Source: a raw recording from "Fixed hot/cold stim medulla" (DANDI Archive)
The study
The authors image live larval zebrafish while the water flowing past them is warmed and cooled, to ask how neurons of the medulla represent hot and cold stimuli.

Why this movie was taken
It is one of many recordings; optical planes were recorded one after another, each during its own run of the same roughly 18 min temperature sequence. Nobody chose it for what it shows, so it may be uneventful. This is plane index 3 of fish 72 (5 days post fertilisation, nac -/-; Elavl3-H2B:GCaMP6s), aimed at the medulla; neighbouring regions may be included. Each small spot is a neuronal nucleus, brighter when its neuron is active. One grey panel, 171 frames, each a 6.3 s average (15 raw frames), 0-1068 s, 0.893 µm per pixel. Approximate water temperature: 25 °C at start; cooling 31-79 s to 20; warming 79-106 s to 24.5, 140-167 s to 30 and 197-225 s to 33; cooling 310-414 s to 20; about 18.5 by 498 s; warming 498-546 s to 24.5 and 629-665 s to 31; cooling 735-813 s to 26 and 873-929 s to 19; warming 971-1011 s to 28; cooling to 26 by 1053 s; warming to the end. Lightly smoothed, fixed contrast, no motion or bleaching correction; speckle is photon noise, focus can drift, and orientation may be rotated or mirrored.

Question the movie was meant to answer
Does the fluorescence of nuclei in this plane change with water temperature, and if so, which ones, where and when?

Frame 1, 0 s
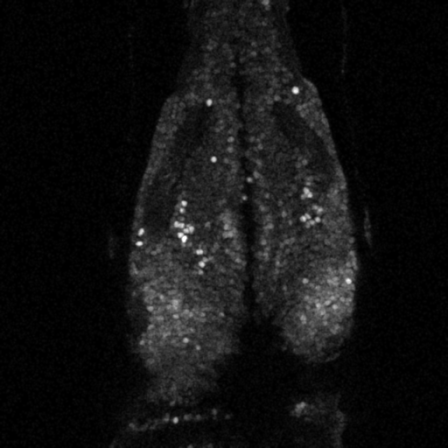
The medulla of a 5-day-old zebrafish integrates sensory input and helps drive tail movements through its projections to the spinal cord. In other larval work, trigeminal and other somatosensory neurons carry temperature signals into the hindbrain, where circuits transform them into responses to absolute temperature or to its rate of change, and then into swimming. Here the water warms and cools in turn, testing which neurons follow heat, cold or change. H2B holds GCaMP6s in neuronal nuclei, so each spot reports nuclear calcium, a slow readout of firing that lingers for seconds.

The two halves of the hindbrain flank a dark midline. The tissue narrows at one end, probably toward the spinal cord, and widens at the other into dense cell fields that may include cerebellum, with a sliver of probable midbrain beyond. Elongated dark lateral zones are probably neuropil, where axons and dendrites leave few nuclei.

At 25 °C, before any ramp, most neurons are dim. Roughly paired lateral clusters of about ten nuclei shine on each side, brighter and more compact on one, with a few isolated bright cells elsewhere. These neurons may be firing tonically or responding to scan onset, or may simply hold more indicator; one frame cannot tell.

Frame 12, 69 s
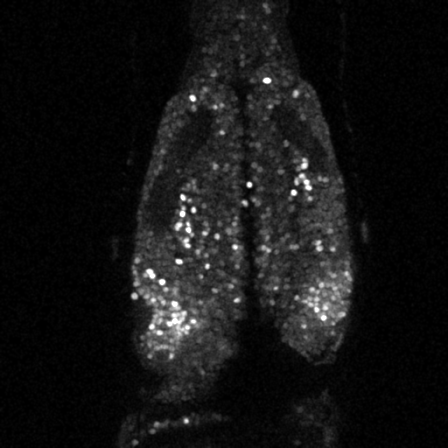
Cooling toward 20 °C coincides with a build-up of nuclear calcium in neurons of the dense lateral fields at the broad end of the hindbrain, possibly cold-driven. About ten nuclei already shone in one field by 25 s, before the ramp; that number doubles by 38 s, at about 24 °C, and approaches thirty by 75 s. The opposite field follows more weakly, mostly after about 44 s. A slow, bilateral rise would suit cells integrating falling temperature or signalling cold, though slow nuclear calcium could also blur a response to cooling rate.

The response is not confined to these fields. The mid-hindbrain clusters and a bright cell near the narrow end were lit by 13 s, so cooling did not start their signal, but the clusters and scattered medial nuclei also brighten through the ramp.

The tissue settled to a different depth, mostly between 0 and 13 s, so many bright nuclei of the first frame were probably replaced by others rather than silenced, and that frame is a poor baseline. Slower drift seems to continue and could contribute to the apparent recruitment. Whether the lateral fields dim on rewarming is the next test.

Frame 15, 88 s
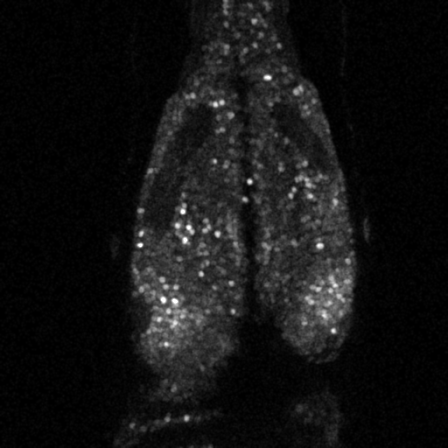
Rewarming has begun (from 79 s), and calcium signal in the stronger lateral field falls between 75 and 88 s, as expected if its neurons follow cold or falling temperature. The test is compromised, however, because the tissue moves through the focal plane at the same time, slightly by 82 s and clearly by 88 s. The two mid-hindbrain clusters, lit before cooling began, also lose several bright nuclei, while different nuclei appear along the lateral edge and many more at the narrow, probable spinal end. A change this widespread probably reflects different cells being sampled, not a warm-evoked wave, although some real activation cannot be excluded.

The opposite lateral field stays comparatively bright, with partly different nuclei shining, so the two sides do not switch off together. H2B-GCaMP6s decays over seconds, and the water is still cool, so lingering calcium or continued firing to absolute cold would both fit. The cold-response idea is neither confirmed nor excluded; the later coolings can test it.

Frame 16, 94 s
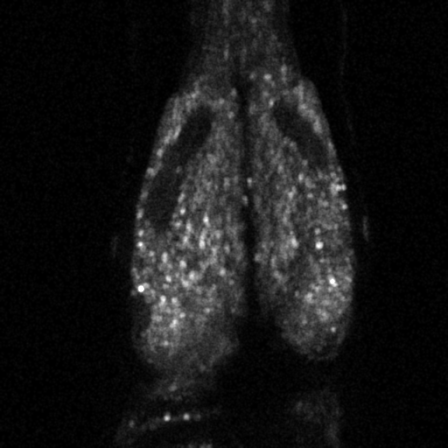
The brain is probably still being displaced midway through rewarming, so this interval says more about movement of the tissue than about thermal coding. The many nuclei that shone at the narrow, probable spinal end at 88 s have nearly all faded within one 6-s step, and the compact mid-hindbrain clusters give way to a denser spread of nuclei, many drawn out along the body axis. H2B-GCaMP6s can dim over seconds, but it cannot stretch nuclei, so movement within the average is likely. This strengthens the view that the 88 s pattern came from sampling other cells. A swim or struggle is one possible cause, but no tail is visible.

A bright lateral neuron and, more dimly, the midline pair keep their positions, so displacement is uneven or mixed with the earlier plane. Both broad-end fields lose their brightest peaks, which fits fading cold signals or blur equally well. Fluorescence averaged over the whole tissue nevertheless rises by about 17%. Blur only spreads light, so a broad increase in neuronal activity has probably begun, although a change in depth may add to it.

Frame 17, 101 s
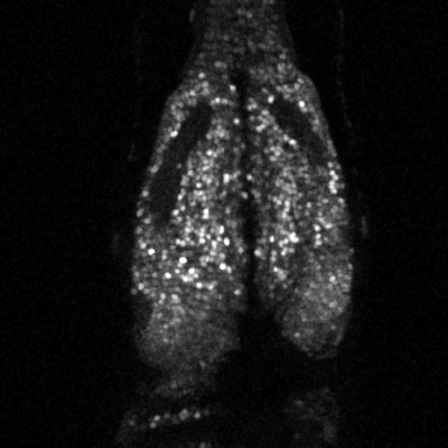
Dozens of neurons of the medial hindbrain are bright on both sides of the midline late in rewarming, near 24 °C, in what is probably a brief, widespread burst of activity. The tissue's mean fluorescence is now about 40% above its level before cooling, and the inner columns, the medial hindbrain and the rims beside the neuropil all share the rise. Refocusing sharpens peaks and exchanges cells, but it does not readily brighten so many regions at once. Nuclei drawn out along the body axis at 94 s are round and separate again, which supports movement as the cause of their stretching. The brain has also slipped about 3 µm toward the narrow end, so warming, or the aftermath of a possible swim, may have activated these cells.

The broad-end fields do not join the burst: their bright nuclei fade to a diffuse glow while neighbouring medial nuclei sharpen, so blur alone no longer explains their loss. That fits neurons falling silent as cold ends, but a tilt or a new depth there would look the same. The midline pair and neuropil outlines persist, whereas several bright lateral cells are gone or replaced, so the sampled plane is partly different. Whether the medial signal lasts at steady temperature is the useful check.

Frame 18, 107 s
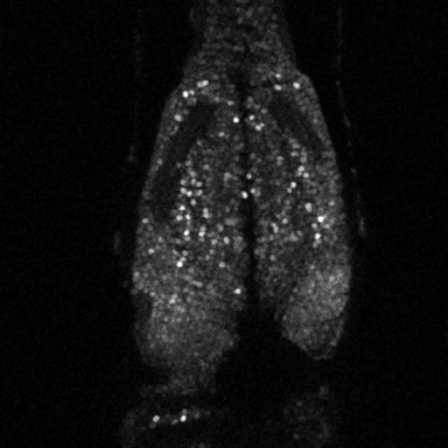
Medial hindbrain neurons lose most of their calcium signal just as warming ends near 24.5 °C, so the widespread brightness at 101 s did not last even one 6-s step. Several medial nuclei dim without changing place, which fits calcium clearing after a brief burst, perhaps around a swim. Other nuclei vanish or appear beside them, and the lateral neuropil changes outline, so another shift in depth probably explains part of the drop.

Groups of bright nuclei flank the midline in the mid-hindbrain again, resembling the clusters lit before cooling. The surrounding pattern of nuclei only partly matches the plane sampled before and during cooling, so the tissue has not settled back; these may be neighbouring members of the same columns, tonically active or indicator-rich rather than newly warm-driven. The midline pair persists and brightens.

The broad-end fields stay diffuse, without strong peaks. Cold-linked activity having ended would explain that, but because a different depth is now sampled, so would the loss of the active cells from the plane.

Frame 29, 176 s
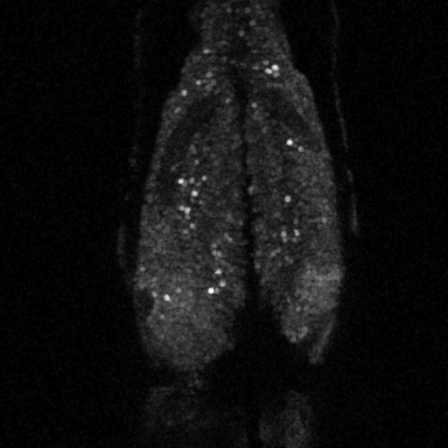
Warming toward 30 °C coincides with a switch in which hindbrain neurons hold the most calcium. At steady 24.5 °C, the paired mid-hindbrain clusters brighten by 119 s and stay bright to 138 s, while much of the surrounding medial activity fades. By 151 s, during the ramp, both clusters have dimmed. Much of their arrangement and the midline pair remain recognisable at 163 s, so reduced firing is plausible alongside a change in depth. This weakens my suggestion that they are simply tonically active or indicator-rich.

A few lateral cells near the broad-end fields are bright on both sides at 151 s, after a hint on one side at 138 s. Some still shine at 163 s, joined by a near-midline cell. They may follow heat or its rate of rise, but one ramp cannot establish that.

By 176 s the ramp has ended and the water is slipping back from 30 toward 29 °C, and those lateral cells have gone dark. The end of warming would explain that, but nuclei at the spinal end and neuropil outlines have changed too, so displaced tissue could explain it equally well.

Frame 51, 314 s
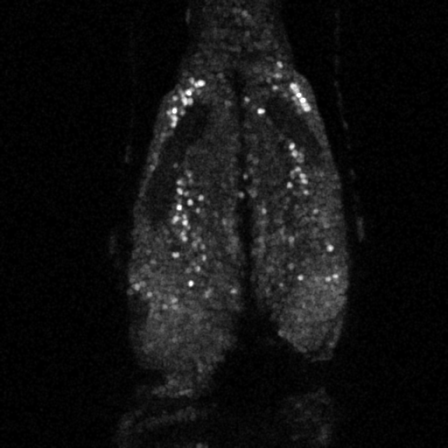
Sustained heat coincides with the clearest bilateral activity so far. As the water warms from just under 29 to nearly 33 °C, neurons lining the inner edge of each lateral neuropil gain nuclear calcium, weakly at 201 s and strongly in paired columns from 214 s. The onset is abrupt and comes with movement: nuclei are drawn out along the body axis at 214 s, so refocusing or a swim may have contributed. Groups at the outer edge near the narrow end also light by 220 s, become dense by 245 s and stay bright through the hold, in which the water slips from 33 to 32 °C. Such persistence outlasts indicator decay from the ramp, so these outer neurons probably keep firing to absolute heat or sustained arousal. Many other nuclei, including a band near the broad end, peak around 220 s and fade, possibly following warming rate.

Lateral edge cells like those at 151 s also reappear around 201-207 s, again early in a ramp.

The plane looks steadier from 270 s, when the columns and outer groups remain lit. The columns' brightness at 33 °C weakens my suggestion that warming reduced firing in the mid-hindbrain clusters. Cooling began only at 310 s, so the columns' slight dimming at 314 s is not yet a cooling response.

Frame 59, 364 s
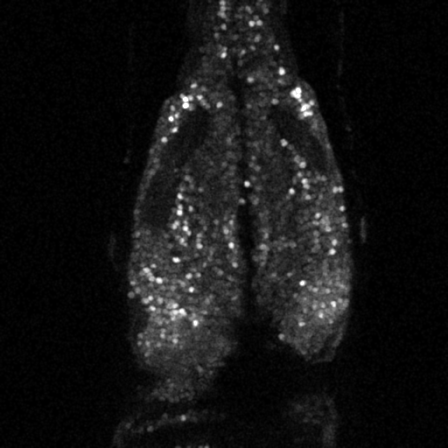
Cooling again coincides with recruitment of neurons in the lateral fields at the broad end of the hindbrain, the strongest support so far for a cooling-linked response there. One field starts to brighten by about 346 s and holds some two dozen bright nuclei by 364 s; the opposite field and its lateral edge follow more weakly, much as in the first cooling. If the ramp is steady, the water is still about 26-28 °C at onset, so these neurons probably respond to falling temperature, or to cooling relative to the recent past, rather than to absolute cold. The lag exceeds 30 s here, but was under 10 s when the first cooling began near 25 °C. A fixed integration time is therefore unlikely; starting temperature seems to matter too.

The inner columns and neuropil outlines largely keep their places, so refocusing alone is a poor explanation. Some drift continues, though, and could account for the nuclei gradually appearing at the spinal end.

The outer groups are strongest around 346-352 s, well into the cooling, and remain bright, with altered arrangement, after a fall of perhaps 7 °C. This weakens my reading of them as absolute heat cells; slow decay or sustained arousal now fits better.

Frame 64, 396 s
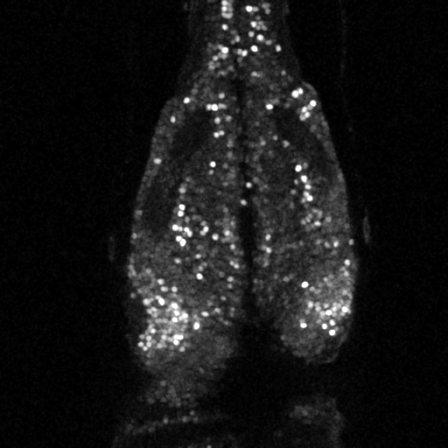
Neurons of both broad-end lateral fields keep gaining nuclear calcium as cooling continues, to roughly 22 °C if the ramp is steady. The leading field fills progressively toward its broad end by 383-396 s, while the opposite field gains a compact cluster of bright nuclei mainly from 383 s. This delayed second side repeats the first cooling, and the continued build-up suits neurons integrating falling temperature, or a staggered set recruited as the water gets colder. Cooling rate and absolute cold still cannot be separated until the ramp stops.

Neurons at the probable spinal end and beside the tip of one neuropil also brighten stepwise, and could be premotor cells engaged by cooling. However, nuclei of the inner columns sharpen over the same period, so slow focal drift probably adds to all these gains.

The outer groups now diverge: one loses most of its bright nuclei by 383 s, whereas the other stays lit with fewer cells. Delayed loss of a heat response is possible, but the asymmetry fits tilt of the tissue as well.

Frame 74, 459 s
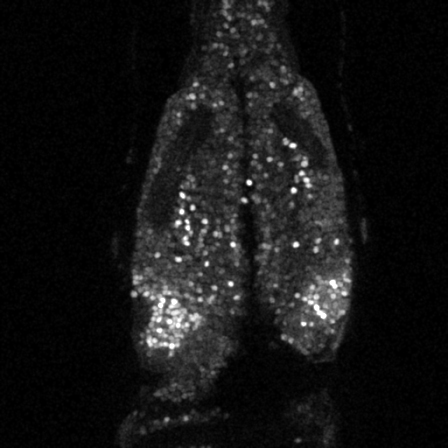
Neurons of both broad-end lateral fields keep high nuclear calcium after the fast cooling ends at 414 s, which favours sensitivity to cold itself, or a long-lasting integrated signal, over a simple cooling-rate response. The leading field is still densely lit at 459 s, about 45 s later, longer than indicator decay alone should allow. The water is still creeping toward 18.5 °C, however, so a weak rate signal remains possible. Their onset in fairly warm water suggests a cue relative to recent temperature that then persists.

The opposite field also stays active, but its bright nuclei change from a compact cluster to a looser spread.

The inner columns are strongest around 408-415 s, then lose nuclei by 440 s, while the midline pair brightens and an isolated medial nucleus appears and persists. The spinal end dims by 427 s, recovers partly at 440 s, then fades again. Falling premotor activity could contribute, but the gradual replacement of nuclei and altered neuropil outlines point to depth drift, which weakens my suggestion of cold-engaged premotor cells.

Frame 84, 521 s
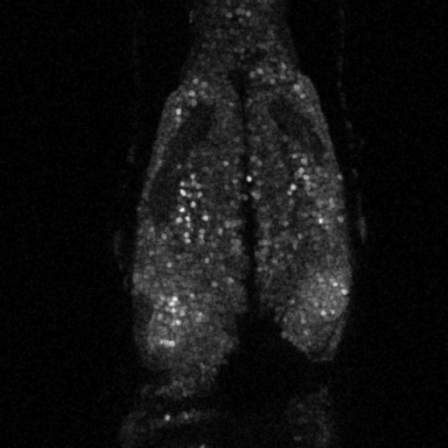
Rewarming coincides with a rapid loss of nuclear calcium in both broad-end lateral fields, the best evidence so far that they are cold-linked. Their bright nuclei thin gradually during the cold hold but are still numerous at 490 s, over 70 s after fast cooling ended, then dim from 503 s, just after warming begins at 498 s, and further by 509 s, to a little over half their contrast. The nuclear pattern around the inner columns is almost unchanged over those steps, and column nuclei keep about four fifths of theirs, so refocusing alone does not easily explain this early fall. Medial nuclei dim more than the columns, so the loss is not unique to the fields.

If the ramp is steady, the water at 509 s is only about 20 °C, far colder than when these neurons switched on. During the first cooling, at the same temperature and a similar depth, more than twice as many nuclei were bright in the leading field. That argues against a fixed cold threshold and favours temperature relative to the recent past, with warming perhaps actively suppressing them.

The steeper loss by 521 s is less secure: the columns change composition, the medial nucleus vanishes and new cells appear along one lateral edge, so the sampled depth has shifted. The spinal end's fading, already under way by 503 s, could be drift or reduced firing.

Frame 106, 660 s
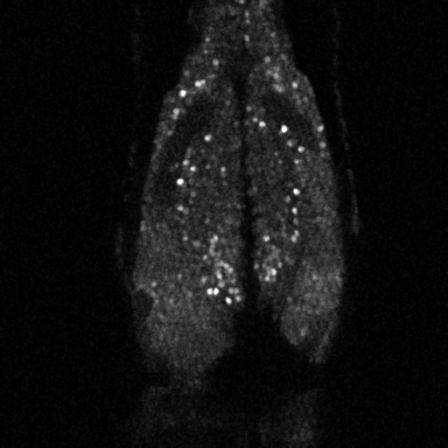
Warming from 24.5 toward 30-31 °C coincides with strong nuclear calcium in paired medial groups near the broad end of the hindbrain, probably a warming-linked response or neurons engaged in a swim. They may belong to the band that peaked during the ramp to 33 °C. Part of one group already shone at 591 s in steady water, faded by 616 s and returned at 635 s, early in this ramp, so its activity is not strictly temperature-driven. By 660 s many nuclei are bright on both sides, but the inner columns, spinal end and neuropil outlines have also changed, so a new depth contributes.

Before that, a few neurons at the lateral edges beside both broad-end fields light at about 641-647 s, early in the ramp, with the depth little changed up to 641 s. Similar cells lit during the ramps at 151 and 201 s, which supports a warming-linked response.

The lateral fields lose most of their bright nuclei by 547 s and stay sparse through the 24.5 °C hold. Inner-column neurons remain bright throughout, which suggests they need no temperature change to stay active. The hold samples a different depth from the cold episode, however, so the fields' sparseness is only weak evidence that their activity ended.

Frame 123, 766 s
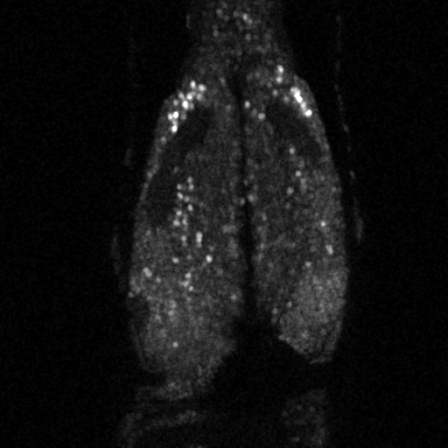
Sustained warmth again coincides with a slow, bilateral build-up of nuclear calcium in the outer groups beside the neuropil near the narrow end. Scattered bright neurons there become dense rows by 716 s, during the 31 °C hold, and both sides are strongest at 748-766 s. The rise starts before cooling at 735 s, so cooling did not trigger it, although it may add to the later gain. Its repetition of the 33 °C episode, including persistence into cooling, revives a heat link and suggests slow integration of warmth, though arousal remains possible.

The medial groups near the broad end do the opposite: many of their neurons dim by 678 s, just after warming stops, and few stay bright by 697 s. That favours a response to warming rate or a brief motor event, although the plane shifts too.

The inner columns recover abruptly at 729 s, in a step that also displaces the tissue, then fade mainly on one side by 766 s as the neuropil outlines change. Nuclei are drawn out along the body axis at 766 s, so movement within the average as well as depth drift or tilt is likely. The lateral fields remain sparse 31 s into cooling, within their earlier lag.

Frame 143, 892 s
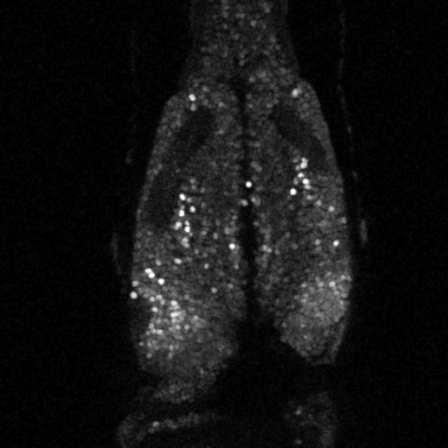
Cooling from 31 to 26 °C recruits neurons of the broad-end lateral fields for a third time, though more modestly, which strengthens the cooling link. About a dozen nuclei in the leading field are lit by 785 s, at roughly 28 °C if the ramp is steady, and about as many remain at 810-829 s. The opposite field again responds more weakly, with only one to three bright cells. Because these fields were sparse during the earlier 24.5 °C hold, their neurons may signal cooling relative to recent warmth rather than absolute cold, although that hold sampled another depth. Their peaks soften by 848 s although the water is still drifting down to about 25 °C, as if adapting to the slower change, then rise sharply by 892 s, 19 s into the next fast cooling.

The outer groups lose most bright nuclei between 785 and 829 s, which fits slow decay of a heat-linked signal, although the plane shifted early in this period.

Neuropil outlines hold fairly steady from 810 s. The inner columns brighten on both sides by 873 s, before the fast cooling could have acted, so slight refocusing or ongoing activity is likelier. A midline nucleus, bright from 810 s, persists through drift and cooling alike.

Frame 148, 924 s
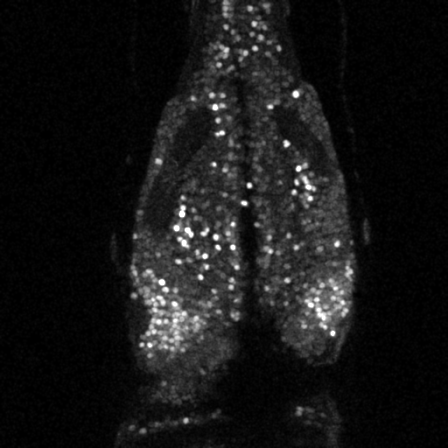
Neurons of both broad-end lateral fields respond to this faster descent toward 19 °C, a fourth cooling-linked recruitment. The leading field, already active, holds over thirty bright nuclei by 911 s, while the opposite field gains its first sharp bright nuclei around 898-905 s and becomes a compact, strongly lit cluster by 917-924 s. If the ramp is steady, that second side switches on near 21-22 °C. It also lit late, at roughly 23 °C, in the first two coolings, and barely responded when the third slowed at 26 °C and drifted to 24 °C, so its neurons may need colder water. The side difference could simply reflect tilt sampling different cells.

Neurons at the spinal end brighten from about 905 s, as in the second cooling, and medial neurons beside one inner column and the second midline cell also gain calcium. Such breadth allows another reading: in other larvae, cooling to 11 °C raised calcium in nearly all recorded hindbrain neurons within about half a minute (PMC8996001), so part of this recruitment may be a direct effect of cold on neurons rather than thermal coding. The first midline nucleus and much of the inner columns keep their places, but a lateral-edge cell fades and neuropil outlines alter slightly by 917 s, so some drift contributes.

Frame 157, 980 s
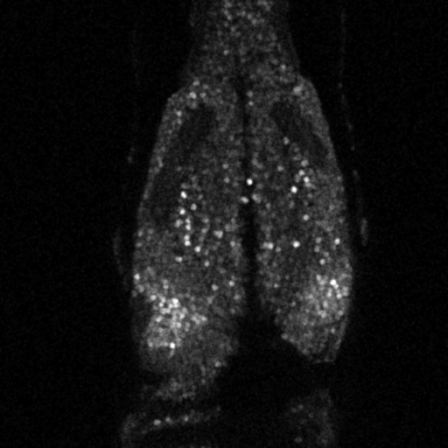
Neurons of both broad-end lateral fields keep high nuclear calcium through the 19 °C hold, then lose much of it soon after rewarming begins, repeating the second cold episode. They remain densely lit at 967 s, 38 s after cooling stopped, then fade to a softer glow by 980 s, 9 s into a warming that has raised the water only about 1 °C, to just under 20 °C. So small a change fits neurons sensitive to the direction of temperature better than a fixed cold threshold.

The evidence is less specific than at 509 s, however: inner-column and medial neurons lose about two fifths of their contrast in the same steps, and spinal-end neurons lose more. The brighter midline nucleus, several column nuclei and an isolated medial nucleus, prominent from 955 s, keep their places, so lateral displacement is small; a shift in depth or broad quieting on rewarming remains possible.

During the hold, the inner columns thin while small medial neurons beside the midline light on both sides by 955 s. Cold may recruit them, but the gradual replacement of nuclei also fits drift.

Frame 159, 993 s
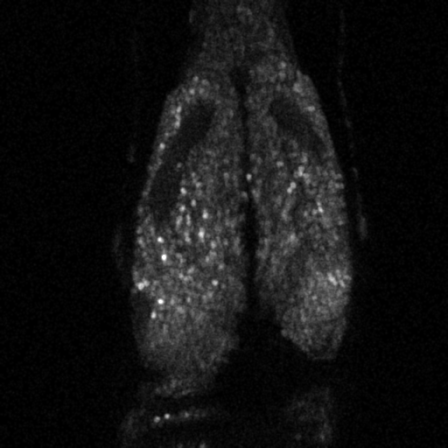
Neurons of both broad-end lateral fields keep losing nuclear calcium as the water warms, to about 23 °C by 993 s if the ramp is steady. The more densely lit field keeps only a core of bright nuclei at 986 s and a diffuse glow by 993 s, while the opposite field retains a few bright cells near its lateral edge. This fits cold-linked firing having ended, as in earlier rewarmings.

The tissue is clearly moving too: one lateral neuropil widens and darkens, the isolated medial nucleus fades, and spinal-end nuclei lose definition. Column nuclei are drawn out along the body axis from 986 s and more so by 993 s, as at 94 s. Depth change therefore probably contributed to the broad dimming at 980 s as well.

Several isolated neurons beside the first field become bright only at 993 s. Lateral cells also appeared during earlier warmings, so they may follow heating. Yet warming could itself shift the preparation, or evoke swimming, and repeatedly bring the same cells into focus.

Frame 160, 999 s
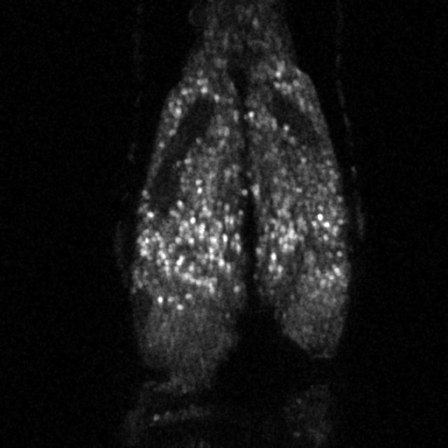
Medial and lateral hindbrain neurons near the broad end light up together within one 6-s step, at about 25 °C if the ramp is steady, probably as a warming-linked or swim-related burst. Mean fluorescence of the tissue rises by about a fifth. Dozens of nuclei shine on one side, including a curved row bordering the diffuse tissue at the broad end, while the opposite side gains a smaller medial group. Similar medial activity appeared during warming at 101, 220 and 660 s, so the association recurs across different absolute temperatures, favouring warming or an evoked motor event over a fixed heat threshold.

The sequence resembles 94-101 s in that movement comes first, but here nuclei are still drawn out along the body axis as the flare appears, so the brain is moving through it. A swim could both displace the brain and activate these neurons. In the neighbouring plane of this fish, in a separate run, stretched nuclei at 132 s, in steady water, were followed by a comparable flare at 138 s, which favours a motor event over warming itself. Refocusing also contributes, because midline and column nuclei have changed. One isolated neuron near the broad end stays bright in place, whereas others seen at 993 s are no longer distinct, which weakens their reading as heating cells.

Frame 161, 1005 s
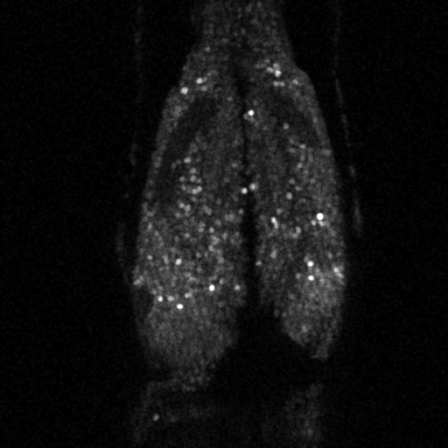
Medial and lateral hindbrain neurons near the broad end lose most of their nuclear calcium signal within one 6-s step, although the water is still warming, to about 27 °C if the ramp is steady. A response that simply tracked warming rate should have continued, so a brief motor-linked burst, a transient onset response or refocusing is likelier. The same collapse followed the 101 s burst; its coincidence with the end of warming at 107 s may therefore have been incidental.

Nuclear GCaMP6s usually clears over several seconds, so such a complete loss probably includes a depth change. The curved row disappears, the neuropil outlines lose contrast and the spinal end dims, while two sharp nuclei appear in the opposite lateral field.

The midline pair, the midline neuron near the narrow end and isolated bright cells on both sides hold their places, so sideways displacement is small. A modest inner-column cluster sharpens on one side. It probably reflects the slowing of movement at a new depth rather than new heat activity: the tissue outline keeps shrinking and the nuclear pattern is now far from that of the cold period.

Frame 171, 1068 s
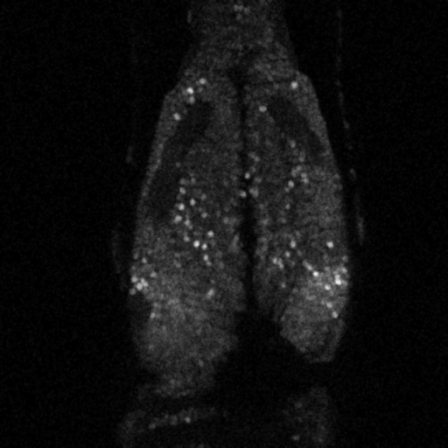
Neurons at the lateral edges beside both broad-end fields regain nuclear calcium as this sequence ends, whereas the fields themselves stay sparse, so this is not a clear fifth cooling-linked recruitment. Small bright groups appear by 1049-1055 s, some 25-30 s into the mild descent from 28 to 26 °C, but they are strongest at 1061-1068 s, after rewarming has begun. Comparable edge cells lit during warming at 151, 201 and about 641-647 s, at depths similar to the present one. Warming-responsive neurons that this depth happens to sample are therefore at least as likely as a lagged cooling response. Refocusing contributes too, because the tissue is returning from its most displaced position of the recording at 1018-1037 s.

A compact medial group on one side is bright at 1018-1024 s, after warming stopped, and fades by 1037 s, so it does not simply track warming rate.

The midline pair disappears by 1018 s and is recognisable again by 1055 s, while the inner columns regroup, so depth change persists. Overall, repeated cooling-linked activity, densest in the lateral fields, remains the best-supported answer; heat-linked activity is less certain.

